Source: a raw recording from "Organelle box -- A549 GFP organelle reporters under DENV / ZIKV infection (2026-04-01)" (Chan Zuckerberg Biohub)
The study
Live human A549 lung adenocarcinoma cells, each well carrying one GFP-tagged organelle marker (SEC61B, TOMM20, EEA1 or CLTA), were imaged in 3D every 6 h in uninfected, Dengue-virus and Zika-virus wells, two replicate wells per condition.

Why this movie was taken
It is one of 18 SEC61B fields from the Dengue wells (A3, A4), this one from A3; matching fields exist for Zika and uninfected wells. It was not chosen for its content and may be uneventful. Left panel: GFP-SEC61B, marking endoplasmic reticulum, as a maximum projection that may not span the whole cell depth (gamma 0.7; brightest parts can saturate). Right: one plane of label-free phase reconstructed from brightfield. Spinning-disk confocal, 0.352 µm per pixel. Four frames, at 0, 6, 12 and 18 h after the first; filming began a few hours after virus was added, dose not given. No channel reports which cells are infected. Cells can move, divide or detach unseen between frames. Bleaching, drift and focus were not corrected. Fields of one well may overlap and are not independent replicates.

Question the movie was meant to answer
Does the distribution or brightness of the ER marker, or the look of the cells, change over 18 h in a Dengue-virus well, and does any change differ from uninfected and Zika wells?

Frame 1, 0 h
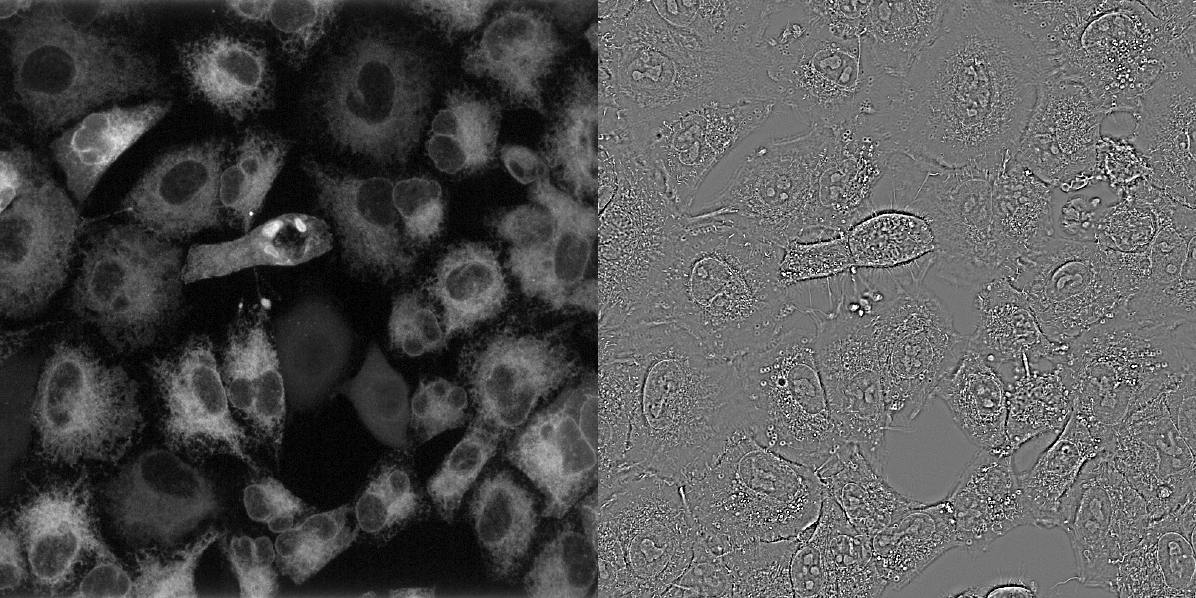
SEC61B is the small tail-anchored subunit of the Sec61 translocon, the channel through which ribosomes thread new proteins into the ER, so its GFP tag outlines nuclear envelope, perinuclear sheets and peripheral tubules. Dengue depends on this membrane: in other work its polyprotein is made at the ER, its RNA is copied in pockets of ER membrane, and virions bud into the lumen. The movie asks whether that use reshapes the ER, though nothing here identifies infected cells.

A few hours after virus addition, most cells keep an ordinary ER: a rim around each nucleus, dense signal beside it, and a lacy network thinning toward the edge. Marker level varies widely between neighbours, probably reflecting uneven expression and cell thickness. Several cells have lobed or multiple nuclei; uninfected fields have them too, so this is a trait of the line rather than a viral effect.

A few cells differ. Two near the central gap show smooth, dim signal without a network, extending over the nucleus; they may express little marker, or carry GFP freed from the membrane. An elongated cell has no nuclear rim: compact, intensely marked bodies flank a dark core, with thick phase edges and thin retraction fibres. It is probably in mitosis, when chromosomes and spindle exclude the ER (PMC9066052), since an uninfected cell looks similar, though its compact bodies are unusual and stress remains possible. At upper right a small contracted cell with granular, ragged phase edges lies beside debris and may be dying. So early, none can be assigned to Dengue.

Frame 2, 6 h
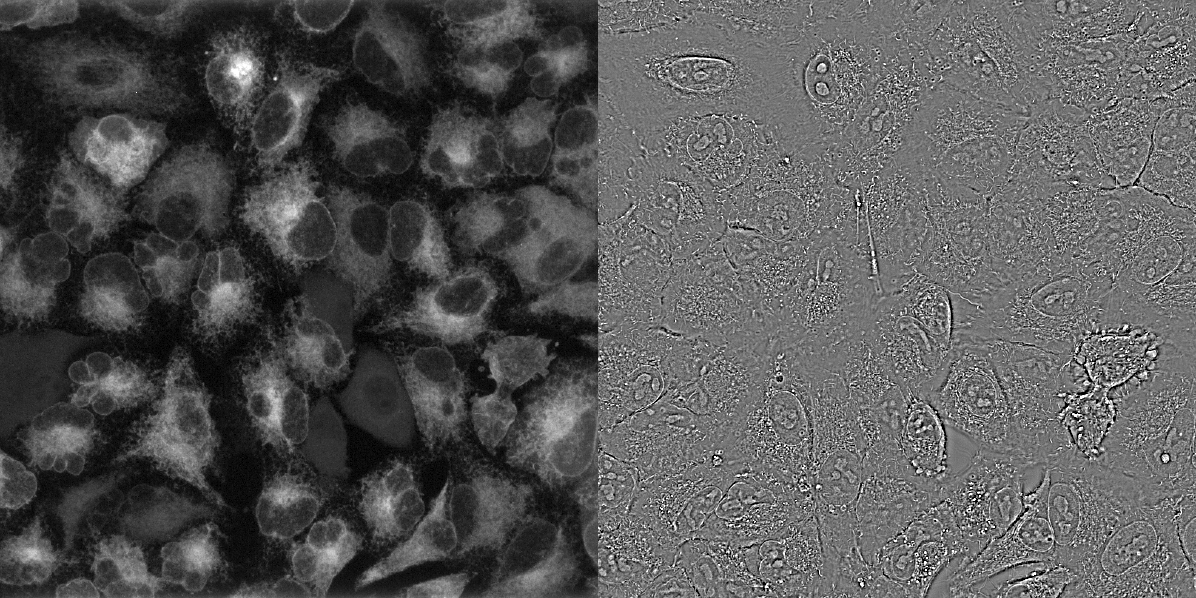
In many cells the ER now lies in a dense but soft-edged mass beside the nucleus, with a loose network reaching outward, whereas at 0 h more cells spread it around the nucleus. Nuclear envelopes marked by SEC61B curve around these masses, and lobed or multi-part nuclei are more evident. In other work, flaviviruses concentrate ER in a perinuclear replication compartment (PMC10754076), so early Dengue remodelling is possible. It is not yet distinctive: in uninfected fields the ER also sits beside lobed nuclei, and here local bright spots have only risen from about 14 to 20 while cells grew to cover 77% of the field from 65%. One cell near the top already holds an intense juxtanuclear patch. Most cells cannot be matched across 6 h.

The elongated cell of 0 h is no longer recognisable; it may have divided, moved or detached. At right two cells joined by a narrow neck have ragged, blebbing phase edges and fine retraction fibres. This is probably a late division, since an uninfected field holds a very similar dumbbell pair, though stress cannot be excluded.

Smooth, dim cells persist, now about three around the central gap. Two are well spread, while one has a thick, partly blebbed phase edge. Survival of the well-spread ones makes low marker expression with autofluorescence at least as plausible as freed GFP.

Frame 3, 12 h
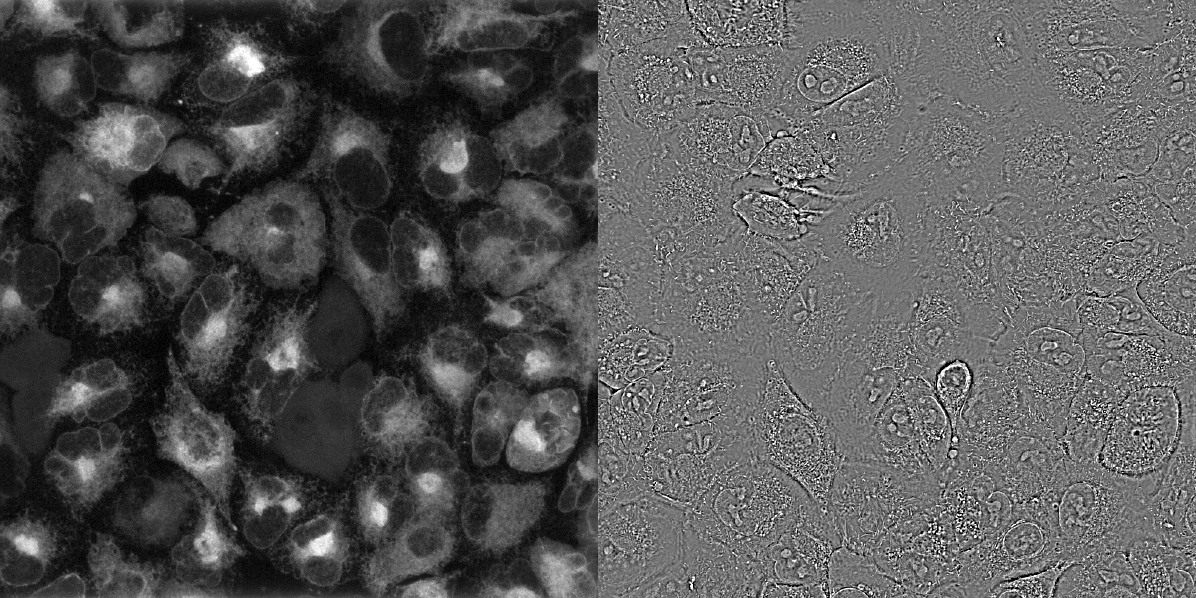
Many cells now concentrate their ER into a compact juxtanuclear mass, the largest step so far. SEC61B, diffuse beside the nucleus at 6 h, forms intense, sharply bounded patches, often in the hollow of a curved or lobed nucleus, while a fainter lacy network persists outside. Such spots rise from about 20 to 36 and the intensely marked area grows about 2.6-fold, yet average SEC61B over the cell-covered area hardly changes, so the marker is mainly redistributed. One patch near the bottom has a paler centre, as if ER surrounds another structure, perhaps the centrosome or Golgi. The smooth, dim cells have not brightened, so stronger illumination is unlikely to explain it.

This strengthens the case for Dengue remodelling: the second Dengue well compacts its ER over the same interval, while the two uninfected fields examined do not, although they also fill in. In other work, flaviviruses gather ER clusters into a perinuclear compartment (PMC10754076). Which cells here are infected remains unknown. Cells vary: a large cell with two nuclei has only a small focus between them.

Division probably continues. At right a rounded cell has no normal nuclear rim, only ER sheets around a dark core with rod-like phase texture, probably chromosomes, yet keeps an intense ER mass to one side. Toward upper left, two small cells with thick, blebbed edges and trailing fibres may be new daughters or stressed neighbours.

Dim cells persist by the gap, favouring low marker expression over dying cells leaking GFP. One has rounded up with a beaded tail but still shows a nucleus, so it is probably retracting. The joined, ragged pair of 6 h is no longer identifiable.

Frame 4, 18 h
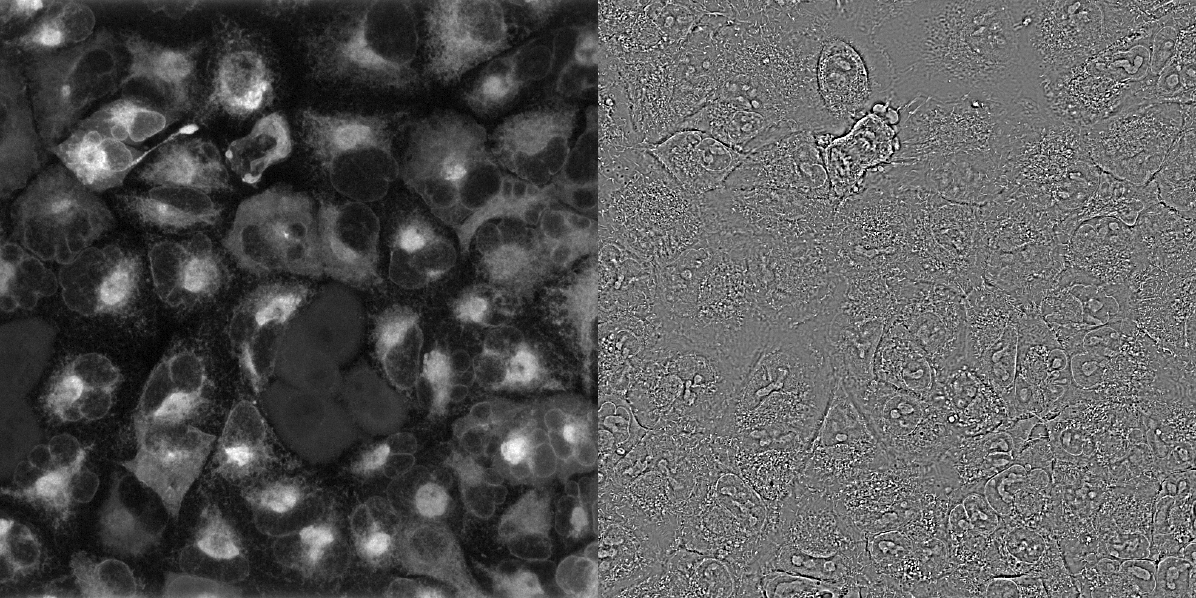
The compact ER state has persisted and reached a few more cells, but concentration has levelled off: local bright spots number about 40 against 36 at 12 h, and the intensely marked area no longer grows. Many cells hold SEC61B in a rounded or wedge-shaped mass seated in the hollow of a lobed nucleus, with only sparse network outside. Average marker over the cell-covered area is much as at 0 h, so membrane drawn from the periphery explains the masses at least as well as newly made ER, though a projection cannot settle it. Uninfected fields of similar crowding still have spread, lacy ER at this time, whereas the second Dengue well shows the same masses, so Dengue is now the likelier cause. SEC61B still cannot show viral replication. The large multinucleate cell keeps diffuse ER and a small focus between its nuclei, so the response is not uniform; it may be uninfected or at an earlier stage.

Near the top, one cell has shrunk into a blebbed body with SEC61B pushed into thick folds around a dark interior. It is probably dying, although a dividing cell can also bleb and clear its ER from the centre. Its neighbour has a rounded, thick phase edge but an intact nucleus with nucleoli and a bright ER patch. Where the two thick-edged cells lay at 12 h, two spread cells now sit side by side, each with a juxtanuclear ER concentration; if they are the same pair, they recovered.

The dim cells by the gap remain smooth and spread, about four in all. A flat dim cell lies about where the tailed round body was, which fits a cell that retracted and respread.

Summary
SEC61B is part of the channel that feeds new proteins into the ER, so its GFP tag shows where ER membrane lies. In other work, Dengue makes its polyprotein, copies its RNA and buds on this membrane. At 0 h most cells spread ER around the nucleus and outward as a lacy network. By 6 h many held it in a diffuse mass beside the nucleus, a state also seen in uninfected cells. The main change came between 6 and 12 h, when these masses gained intense, sharply bounded patches, often in the hollow of a lobed nucleus; intensely marked area rose about 2.6-fold. At 18 h rounded or wedge-shaped masses were common, with sparse network outside, but concentration had levelled off. Average marker over the cell-covered area stayed nearly constant, which favours redistribution of ER over a large gain. Not all cells responded: a large multinucleate cell kept diffuse ER with a small focus at 12 and 18 h. Cells filled most of the open gaps. Several thick-edged or rounded cells were probably dividing (the elongated cell at 0 h, the joined pair at 6 h, a rounded cell at 12 h). Clear damage was sparse: a small contracted cell at 0 h and a shrunken, blebbed cell at 18 h, probably dying.

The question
Yes for distribution, little for overall brightness. Compact spots of SEC61B rose from about 14 to 20, 36 and 40 in this field, and from 8 to 32 over 18 h in a field of the second Dengue well. They stayed at about 4 to 13 in two uninfected fields, one of which became equally crowded. The brightest 5% of cell area held 14% of the marker at 0 h and 17% at 18 h here (13% to 17% in the other Dengue well), but fell slightly in uninfected fields. Shared crowding, time in culture, imaging and the same marker therefore do not explain it well. In two Zika fields the change was weaker and later (5 to 24 and 9 to 20 spots): most cells kept spread ER, while a few had large, bright, rounded or ring-like SEC61B bodies, unlike the single juxtanuclear mass common here. Average marker over cell area was nearly flat here, and clipping affected under 0.1% of the field, though projection depth and focus still prevent a measure of total SEC61B. In phase, most cells look little altered beyond closer packing, with a few rounded or blebbed cells, as in the uninfected fields. The comparison rests on one field per well and two wells per condition, and infected cells are not identified, so it supports Dengue as the likely cause without proving it cell by cell.

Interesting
1. Compact ER often sits in the hollow of a lobed nucleus. The mass may indent the nucleus, or may settle into an existing hollow. Lobed nuclei were present at 0 h and are common in uninfected fields, so virus need not create the hollow. In other work, movement of Zika replication compartments toward the nucleus did not need microtubules (PMC10754076). Frequent imaging with DNA and centrosome markers, with and without microtubule disruption, would show which comes first and whether Dengue behaves alike.

2. Smooth, dim cells form a small cluster by the former gap, with about two cells at 0 h, three at 6 h and four at 12 and 18 h. They may be a dividing lineage that lost the marker, though migration is possible; I am fairly confident of low expression, since a Zika field holds similar cells from its first frame, and unsure of division. Tracking at short intervals and an antibody to endogenous ER would test this, and show whether ER compacts without tagged SEC61B.

3. Neighbours differ strongly, from compact to diffuse ER. This could reflect uneven infection, timing or marker level. The variation is clear; infection as its cause is a guess, though in other work perinuclear ER signal rose with a Dengue infection reporter in single cells (PMC9640912). Staining the same cells for dsRNA and viral NS3 would test it.

